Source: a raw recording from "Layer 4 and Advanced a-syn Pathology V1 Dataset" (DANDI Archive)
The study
Alpha-synuclein preformed fibrils, which seed Lewy-like aggregates, were injected into mouse primary visual cortex (V1), and neuronal calcium was imaged there in vivo: in layer 4 (Scnn1a-Cre:GCaMP8s mice, 3-6 months later) and at an advanced stage (Thy1-jRGECO1a mice, 11-13 months).

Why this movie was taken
It is one of many recordings in the advanced-stage set, not chosen for what it shows, so it may be uneventful. Live Thy1-jRGECO1a mouse 1215, V1, 12 months after injection in the study; the file does not say whether it got fibrils or was a control. Spontaneous run, two-photon. jRGECO1a, a red calcium indicator in excitatory neurons, brightens when they fire; it does not label aggregates. Left: fluorescence, fixed contrast. Right: same field, dF/F above each pixel's 30th percentile, 0% black to +31% white; fine speckle is noise, embossed edges are tissue motion. Raw frames 512-1111 of 3000 (10 Hz), 4 averaged per frame (0.4 s), 150 frames, 0-59.6 s of the clip. Rigidly aligned, smoothed in time and space, so brief events are blurred; bleaching is uncorrected. Scale not recorded; view may be rotated or mirrored.

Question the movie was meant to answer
Without a stated visual stimulus, does fluorescence in this field change over the minute, and if so where, when and how synchronously?

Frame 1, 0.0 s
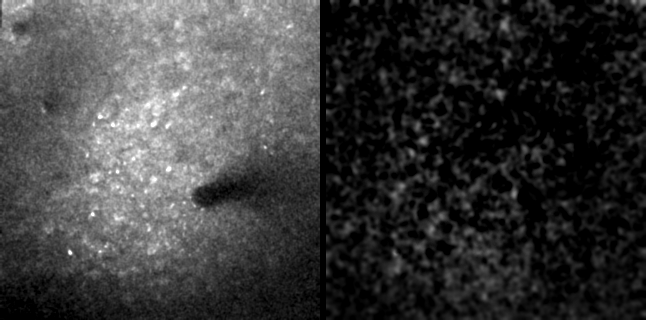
Excitatory neurons of mouse V1 fill this field: their somata, dendrites and axons carry jRGECO1a, which brightens when spikes open voltage-gated channels and calcium enters. Their intertwined processes probably make up most of the diffuse glow, with a few soma-sized patches within it. The dark club-shaped gap is most likely a blood vessel, since unlabelled blood contains no indicator and absorbs light. The small, sharp bright spots need not be active cells: in other work jRGECO1a accumulates in lysosomes, and lipofuscin autofluoresces in old cortex. They cannot be read as alpha-synuclein aggregates, which this indicator does not label.

Without a stated visual stimulus, V1 is still driven by recurrent cortical connections, thalamic input and arousal. In other recordings this yields sparse firing of single cells or shared waves across the neuropil. The experiment asks which pattern appears in a circuit that may, if this animal received fibrils, carry long-standing pathology.

At this moment the population looks near its baseline. dF/F is low and speckled, and the few brighter flecks, including one in the close-up, do not coincide with clear cell bodies and cannot be told from noise in one frame. The bright puncta on the left have no strong dF/F counterparts, so their brightness is mostly resting signal rather than a calcium rise.

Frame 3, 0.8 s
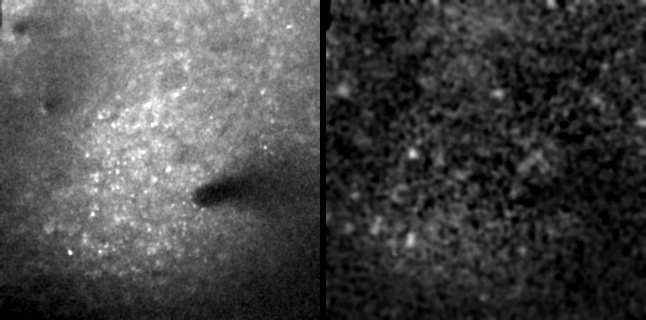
The whole population brightens together while a few small sites rise on their own schedules. The diffuse glow climbs by about 3–5% within 0.8 s in every part of the field, as expected if shared input raises calcium in the mesh of axons and dendrites. Within it, one compact site left of the vessel strengthens steadily over 0.8 s, another nearer the lower left stands out only at the end, and a third near the left margin appears by 0.4 s and persists. These staggered onsets would fit sparse spiking in individual neurons or processes, with calcium entering and jRGECO1a following.

A change of focal plane is a weak explanation here, because the resting puncta keep their contrast; the opening frame merely looks crisper because it is averaged with fewer neighbours. The diffuse lift is less secure than the sites, since a shared change in the light reaching or leaving the tissue would look much the same.

The fleck above the vessel recurs in place at all three times and strengthens slightly, so it is probably a weakly active site rather than noise.

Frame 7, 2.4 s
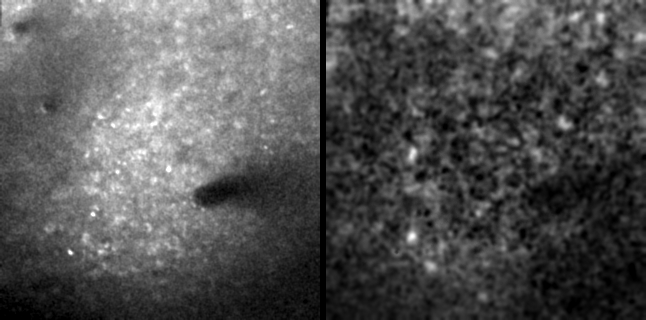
One lower-left site behaves most like a calcium transient: it brightens sharply by 1.2 s, stays high to 2.0 s and is fading by 2.4 s. In Thy1-jRGECO1a mice the indicator loses half its signal in about 0.11–0.18 s (PMC6181368), so a plateau this long suggests repeated spikes rather than one. The site left of the vessel stays raised throughout with little decay, while the left-margin site and the fleck above the vessel fade. These differing time courses argue against one event dominating all the cells.

The diffuse lift strengthens at 1.2 s, eases by 2.0 s, then returns across the field by 2.4 s, most strongly along the upper edge. Shared input to the neuropil could do this. The focal plane does begin to shift now: resting puncta keep their contrast until about 1.2 s, then lose nearly a tenth of it by 2.0–2.4 s. The lower-left rise came before that shift, which favours calcium there. The second diffuse lift and the new spots above and right of the vessel and at lower left coincide with it, so they are weaker candidates for activity.

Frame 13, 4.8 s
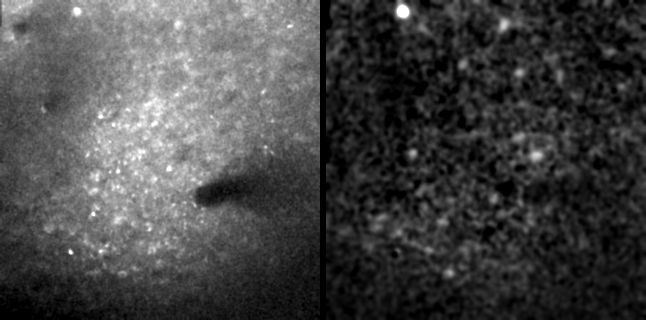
Several neurons or processes now appear to fire in sequence rather than together. A lower-left site shows the clearest calcium transient so far: it is bright by 2.8 s, stays so through 3.6 s, dims at 4.0 s and is gone by 4.4 s. A smaller neighbour below it is bright mainly at 3.2–3.6 s, so the two could be parts of one cell or separate neurons sharing input. Near the upper-left edge, a rounded body, dim at 2.4 s, emerges at 3.6 s and stays bright to 4.8 s, probably a soma in a longer train of spikes.

The focal plane is still displaced through 4.0 s and settles by about 4.8 s, and dF/F becomes streaked near 4.0 s, so movement may explain the spots above the vessel at that time. It explains the main transients less well: the lower-left site rises and falls completely while the resting puncta stay equally softened, and the upper-left body remains bright as they recover. Meanwhile the diffuse neuropil lift peaks near 2.8 s and subsides, and the "persistent" site left of the vessel fades before returning weakly, arguing against sustained activity there.

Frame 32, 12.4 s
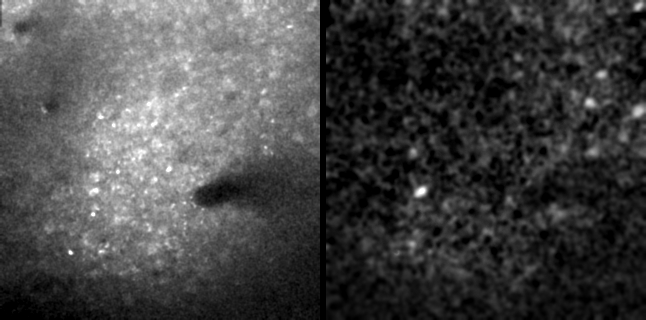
A loose group of neurons near the upper edge becomes active with overlapping but staggered timing, then falls quiet. The upper-left rounded body holds its signal from about 3.6 to 7.6 s, some 4 s, which a fast indicator can show only if the cell keeps spiking. A second to its right, faint at 4.4 s, is bright from 5.2 to 7.6 s. By 7.2 s two more have lit up between and below them, with another at the upper edge. By 8.8 s most are near baseline. The neuropil rises with them, by about 2% across most of the field at 5.6–6.8 s, and falls again by 8.0 s, so local recruitment occurs within a weak shared lift. The focal plane is steady throughout, which favours calcium.

After near quiet at 9.6–10.0 s, a larger diffuse rise of about 4% crosses every part of the field by 10.8 s, with few compact sites at its peak, and drains over the next second. Shared input to fine processes could cause it. A separate site just below the first upper-left body is bright at 11.2–11.6 s.

At 12.4 s several sites toward the right margin and one at left are bright. The resting puncta do not lose contrast, so sparse spiking is more likely than movement.

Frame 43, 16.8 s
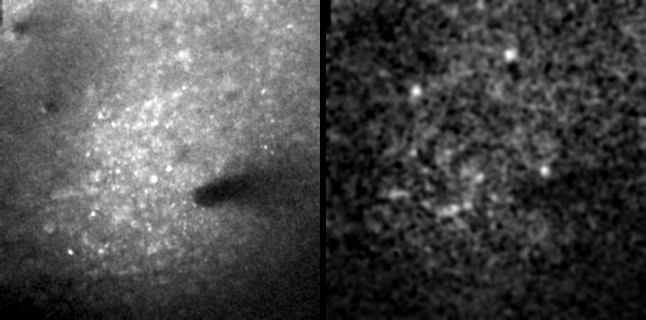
Activity passes between small groups of neurons until a shared lift arrives at 16.8 s. The left site bright at 12.4 s peaks at 12.8 s and fades by 14.0 s while the focal plane holds steady, as a calcium transient would. The right-margin sites take turns: one is already fading by 12.8 s while another peaks at 13.2 s and is gone by 14.0 s.

Above the vessel, one compact site rises at 14.0 s, peaks at 14.4–14.8 s and weakens by 15.2 s. Three neighbours follow within 0.4 s of each other at 15.2–15.6 s and fade by about 16.4 s. Below, a site left of the vessel tip peaks at 14.8 s. The lower-left site that fired at 2.8–4.0 s fires again at about 15.6 s, this time more weakly and without its lower neighbour. Local recurrent input could recruit such small groups in turn.

At 16.8 s the neuropil rises by about 4% across the whole field with several bright spots. A shared input could cause this, but the resting puncta begin to lose contrast at the same moment, so a focal shift probably contributes. The new punctum left of the vessel and the spot on the vessel's upper edge are therefore suspect.

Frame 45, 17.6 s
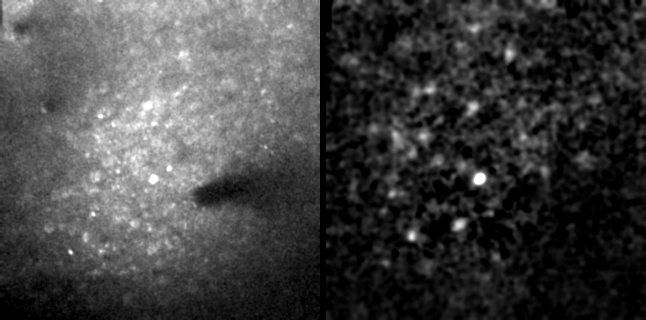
The shared lift at 16.8 s is brief: the neuropil stays high across the field through 17.2 s and falls back by 17.6 s, especially around and below the vessel, leaving scattered compact sites with different timing. The sites near the upper edge and at the vessel's upper margin stay bright at 17.2 s and then fade, while one at lower left appears at 17.2 s and persists. A second one there and another well above it stand out only at 17.6 s. Separate neurons or processes firing in succession could produce this order.

The strongest change is left of the vessel, where the punctum noted at 16.8 s grows brighter and saturates dF/F at 17.2–17.6 s. A burst could drive that much calcium into one cell or process. However, this is also a strong change of focal plane, with the resting puncta losing about a sixth of their contrast by 17.6 s. A bright body drifting into focus, perhaps indicator-filled or autofluorescent, is therefore at least as likely. Whether it decays like a transient will help distinguish these.

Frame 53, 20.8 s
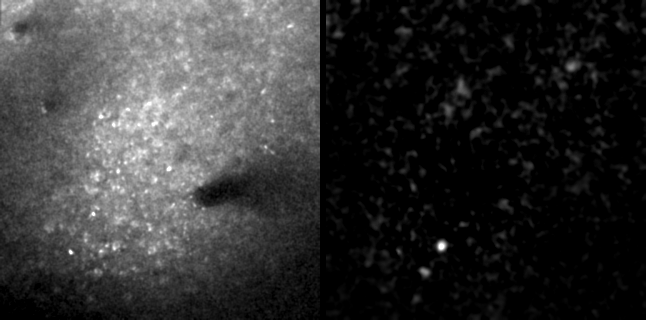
Two central neurons or processes complete brief events with offset timing. The saturated site left of the vessel is still bright at 18.0 s and almost gone by 18.8 s. Another above it, already rising at 17.6 s, peaks at 18.0 s and has largely faded by 18.8 s. The focal plane remains displaced until about 20 s, so these falls do not simply track its return; short bursts followed by calcium clearance are now the likelier cause. A body near the upper-left edge rises as these fall, is brightest at 18.4 s and fades by 19.6–20.0 s, again suggesting separate activity.

At 19.6 s the diffuse signal rises by about 5% over nearly the whole field, then drops by about 7% everywhere between 20.0 and 20.8 s. The plane is recovering through both changes, so shared calcium and refocusing cannot be separated here.

Two lower-left sites are bright at 20.0–20.4 s; one persists at 20.8 s while the other fades. They are the same pair that lit together at 3.2–3.6 s, so they probably belong to one cell or to two neurons that share input.

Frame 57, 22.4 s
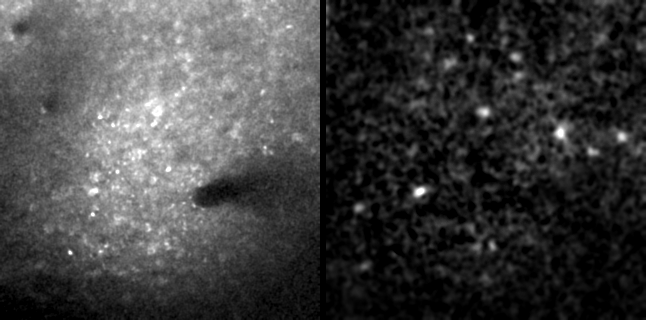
Activity turns from near silence to a widely shared rise. At 21.2 s the population is quiet. Neuropil above and right of the vessel lifts first at 21.6 s, strengthens at 22.0 s and reaches more of the field by 22.4 s. Two sites near the upper edge stand out at 22.0 s, and at 22.4 s several more brighten sharply across the upper and right field, with another far left of the vessel. Some match soma-sized patches that brighten in the fluorescence, so they are probably cell bodies. Shared input first depolarizing dendrites and axons, then driving some neurons to spike, would fit this order. The diffuse lift is no larger than earlier ones, but here it comes with about eight separated sites at once and without a loss of focus: the resting puncta keep their contrast, which makes calcium the better reading. The site left of the vessel that was bright at 12.4–13.2 s is among those firing again.

The saturated lower-left site loses most of its signal between 20.8 and 21.2 s. That is as fast as jRGECO1a allows in these mice, with half-decay near 0.11–0.18 s (PMC6181368), so it needs no movement to explain it.

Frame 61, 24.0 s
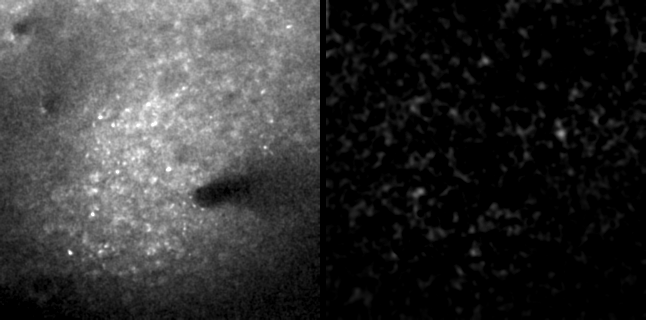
The shared rise breaks up into separate neuronal transients, then the population returns to near silence. The strongest two sites, one left of the vessel and one above and right of it, brighten further through 22.8–23.2 s, dim by 23.6 s and are faint by 24.0 s. The central site above the vessel is lost by 23.6 s, the right-margin and far-left sites peak at 22.8 s and fade by 23.6 s, and an upper pair is brightest at 22.8–23.2 s. These different decay times favour calcium, with each cell firing its own burst within a shared active period. Signals lasting more than a second outlast the indicator's own decay, so the longest probably reflect continued spiking.

The site above and right of the vessel carries a short process that brightens with it, probably a soma and proximal dendrite. A fainter branched streak left of the vessel tip could be another active dendrite.

The neuropil subsides from 23.2 s and reaches a low at 24.0 s, about 4–5% below its peak, in every part of the field. The resting puncta change very little during this fall, so refocusing is not needed to explain the quiet; calcium draining from many fine processes together would fit.

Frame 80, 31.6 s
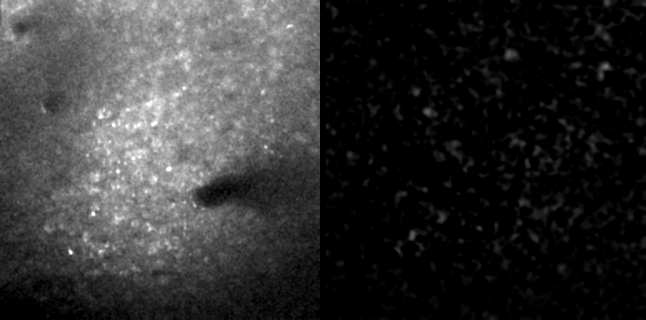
The population stays mostly quiet after the shared rise, with three smaller episodes of activity. At 25.2 s one compact site toward the upper right brightens strongly, with a weaker one above the vessel and a slight lift in the surrounding neuropil. The stronger site fades over about a second, slower than jRGECO1a alone would, so its firing probably tapered off rather than stopping at once.

At 27.2 s a single site in the upper field rises and falls within about 1.2 s, again with a slight diffuse lift. It is one of the cells that joined the upper group near 7.2 s, so it has fired twice.

At 28.8–29.2 s the neuropil lifts again, mainly across the upper field while the lower right falls slightly, and two neighbouring sites left of the vessel tip stand out. Both are gone by 30.4 s. Shared input could raise calcium across many fine processes while driving only a few cells strongly, and a pattern this uneven is harder to explain by a common change in light.

By 31.6 s only faint, scattered sites remain, with no loss of focus. This recruitment is weaker than at 22.4 s, and its irregular timing gives no evidence of a regular rhythm.

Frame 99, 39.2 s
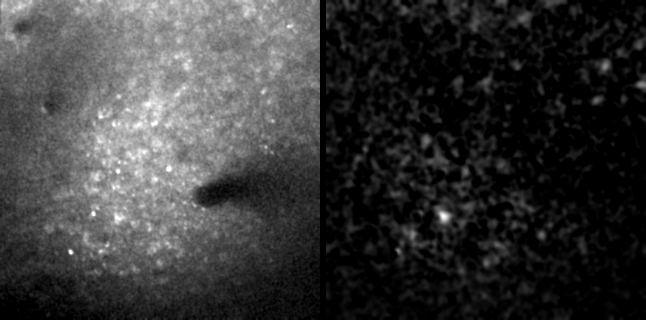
The neurons go through a brief rise, a long near silence and the start of a larger climb. At 32.8 s neuropil lifts across the upper and right field, with one compact site above the vessel standing out, in the same place as the fleck seen in the opening second. That site is gone by 34.0 s, while a weaker lift remains, mainly in the upper field, and subsides by 35.2 s. Shared input reaching many fine processes but firing few cells strongly would fit this, as at 29.2 s.

A site toward the upper right keeps its own schedule: faint at 31.6 s, bright at 34.0–35.6 s, weak at 36.8 s, nearly absent at 38.0 s and back at 39.2 s. Repeated bursts in one neuron could do this.

The diffuse signal is at a low at 37.6 s and then climbs across the field. From 38.4 s a body below and left of the vessel tip brightens, and by 39.2 s it is strong in fluorescence too, amid a patchy neuropil lift. The resting puncta lose about 5% of their contrast at the same time, so refocusing is a possible alternative to a burst; its decay may help decide.

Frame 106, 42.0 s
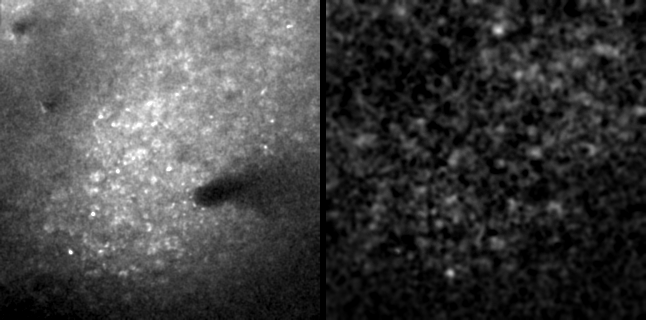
Neurons below and left of the vessel tip fire in succession while a slower shared rise builds in the neuropil. The body that brightened at 39.2 s holds through 39.6 s, dims at 40.0 s and is nearly gone by 41.2 s. It fades steadily while the focal plane first shifts further at 40.0–40.4 s and then recovers, so the decay favours a calcium transient over refocusing. A smaller site below it appears at 40.0 s, saturates dF/F at 40.4–40.8 s and is weak by 41.2 s. This is the lower-left site that fired at 2.8–4.0, 15.6 and 20.4 s, so one neuron or process is probably bursting repeatedly. A third, lower still, emerges at 41.2–42.0 s. They could be neighbouring cells recruited in turn. Two upper-right sites likewise fade one after the other.

From 40.8 s the upper-right neuropil lifts further, and by 42.0 s the whole field is raised about 8% above its low at 37.6 s, the longest climb yet, with a site near the upper edge strengthening throughout. The puncta are sharp again by 41.2 s and change little after that, so refocusing does not account for the final spread; shared input is a likelier cause, though a common change in light could contribute.

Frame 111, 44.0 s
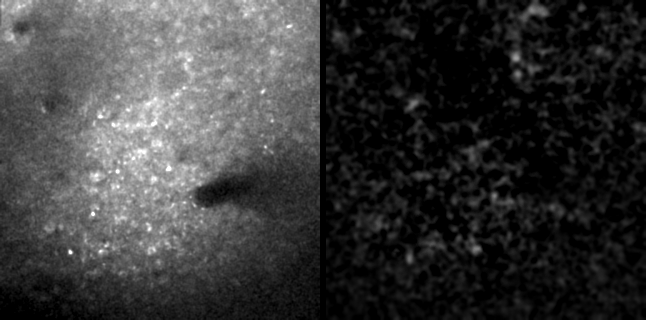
The shared rise peaks and drains away while a small cluster of neurons in the upper field fires within it. The neuropil lift strengthens left of the vessel by 42.4 s, stays high at 42.8 s, then weakens from 43.2 s and has largely subsided by 44.0 s. Puncta and the vessel edge change little throughout, so falling calcium in many fine processes is a better explanation than refocusing, though a common change in light is not excluded.

In the cluster, one compact site, weak at 42.0 s, saturates dF/F at 42.8–43.2 s, dims at 43.6 s and is weak again by 44.0 s. Its broader neighbour fades earlier, whereas a smaller one above outlasts it. These unequal decays suggest separate bursts in cells or processes probably sharing input. The upper-edge site is already fading at 42.8 s.

A site well left of and above the vessel tip appears only at 43.6–44.0 s. It is too weak to assign to a cell, but with a steady focal plane it could be one more brief, separately timed event as the neuropil quiets.

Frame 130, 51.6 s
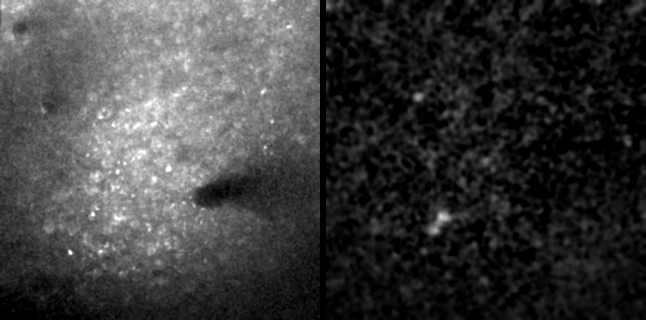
The diffuse signal falls to its lowest level at 44.8 s, then rebounds twice across the whole field before individual neurons fire sparsely again. It rises about 7% by 45.6 s, drops by 46.4 s and rises about 5% by 47.2 s, each time in every part of the field, with the central neuropil brightest and almost no compact sites at the first peak. Pulses of shared input could do this. The focal plane is steady, but bright puncta vary roughly in proportion to the field, so a brief change in excitation or in absorption by overlying blood is a serious alternative.

Compact sites follow as the second lift falls. An upper-edge body, probably a soma, is bright at 47.2–48.0 s. A site above and left of the vessel and another far left peak at 48.4 s, among at least four active sites at 48.0–48.4 s, and most are gone by 49.2 s. Spiking thus overlaps or follows the end of this shared lift.

Single sites appear at 50.0 and 50.8 s. At 51.6 s the field lifts again, and two adjoining sites below and left of the vessel tip brighten strongly. The upper one is where a body fired at 38.4–40.8 s, so a repeat burst with an active neighbour is likely, and the plane is steady.

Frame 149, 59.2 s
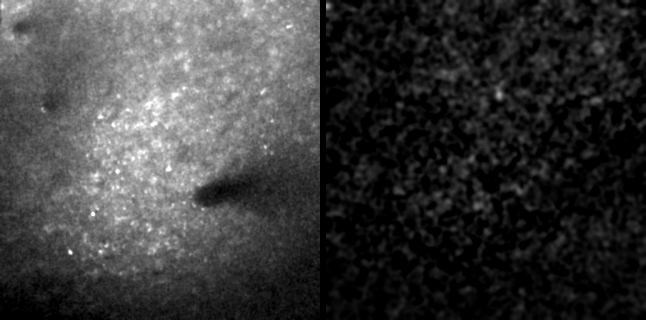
The neurons quieten, then show another shared lift and scattered repeat firing. The diffuse lift and the pair below and left of the vessel tip peak together at 52.0 s and are gone by 52.8 s, and the population is quietest near 53.2 s. At 55.2 s the signal rises about 3% across the field, most around, left of and below the vessel tip, with several compact sites within it. One of them, left of the vessel, also fired at 12.4–13.2 and 22.4–23.6 s. The upper-edge body active at 47.2–48.0 s fires again at 56.0–56.4 s, and a site left of and below the vessel tip peaks at 56.4 s after the lift has fallen.

At 57.6–58.0 s only the upper member of the earlier pair returns, so the two are probably separately active cells or processes. A site above the vessel is active at 52.0–52.8 s, again at 57.6–58.0 s and more strongly at 59.2 s, suggesting repeated bursts. Focus is steady throughout.

Over the minute, compact sites were sparse and mostly staggered, while the diffuse signal rose and fell in phase across the field without a regular rhythm. Without knowing this animal's treatment, none of this can be attributed to pathology.

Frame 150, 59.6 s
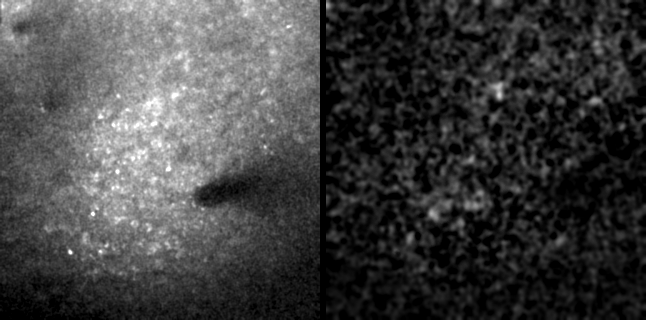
The neuron or process above the vessel is still gaining calcium as the clip ends. Its site, active at 57.6–58.0 s, brightens again from 59.2 to 59.6 s and now includes an adjoining patch above. Because jRGECO1a loses half its signal within about 0.11–0.18 s in Thy1 lines (PMC6181368), a continuing rise implies continuing spikes; the added patch may be a second part of the same cell or an active neighbour.

The surrounding neuropil rises with it by about 2% in 0.4 s in every part of the field, most around and below the vessel tip, where a loose group of patches stands out. Shared input could raise calcium in these processes together, as suggested at 55.2 s, although a common change in light would also reach the whole field. The resting puncta keep their contrast, so a focal shift is unlikely; the last frame only looks grainier because it is averaged with fewer neighbours. The clip stops before any decay can be seen, so the picture remains one of staggered compact sites within a diffuse signal that is shared across the field.

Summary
Excitatory V1 neurons carry jRGECO1a in their somata and processes. Spiking admits calcium, the indicator brightens, and in Thy1 lines it loses half its signal within about 0.11–0.18 s (PMC6181368), so signals lasting a second or more suggest continued spiking. Recurrent connections, thalamic input and arousal can drive such spiking without a stimulus, though none was measured here.

The field brightened within 1.2 s of the start, then small sites rose and fell in turn (0.8–4.8 s). An upper group was active at 3.6–8.0 s, one body for about 4 s. Diffuse rises crossed the field at 10.8, 16.8–17.2 and 19.6 s. From near silence at 21.2 s, another joined eight or nine separated sites at 22.4–23.2 s and broke up by 24.0 s. Weaker episodes followed at 25.2, 27.2, 29.2 and 32.8–33.2 s. The longest climb ran from 37.6 to 42.4 s, collapsed by 44.8 s, and was followed by field-wide lifts at 45.6, 47.2, 52.0 and 55.2 s and at the end. The focal plane clearly shifted only at about 2–4, 17–20 and 38–40.4 s.

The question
Yes, fluorescence changes, on two scales. Compact sites, usually lasting about 0.4–2 s, appear across the upper and right field and left of and below the vessel tip; their timing is mostly staggered, with partial synchrony at 22.4–23.2 s. The diffuse signal is different: after removing the slow decline (about 6% over the minute, possibly bleaching), it fluctuates by about ±5% in phase across the whole field, with no lag at 0.4 s resolution and no regular rhythm. In other work, V1 neuropil signals are coherent over at least 200 µm (PMC5519560), so shared input is plausible. But a common change in excitation or blood absorption is not excluded, especially after 41 s, when bright puncta vary with the field. Smoothing blurs exact timing. Treatment is unknown, and another spontaneous run from this mouse and one from another mouse show similar field-wide fluctuation, so the movie says nothing about pathology.

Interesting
1. Some sites fire repeatedly in place. One at lower left is bright at 2.8–4.0, 15.6, 20.0–20.8 and 40.4–40.8 s, strongly joined by its lower neighbour at 3.2–3.6 and 20.0–20.4 s. One left of the vessel fires at 12.4–13.2, 22.4–23.6 and 55.2 s. Repeatedly bursting cells are likely (moderate to high confidence). Volumetric imaging with a calcium-independent reference fluorophore would test whether the pair is one cell.

2. Diffuse level and the number of active sites are only loosely related: the lifts at 10.8 and 45.6 s recruited few sites, that at 22.4 s many, and sites at 48.0–48.4 s followed a lift. Shared input and local spiking may be partly separable (low to moderate confidence). Neuropil and soma traces with a reference channel, pupil and running records would test this.

3. Several bright puncta persist all minute with little dF/F, possibly lysosomal jRGECO1a, known in these mice (PMC6181368), or lipofuscin (low confidence). Spectral imaging, unlabelled littermates and post-mortem LAMP1 staining would distinguish them.

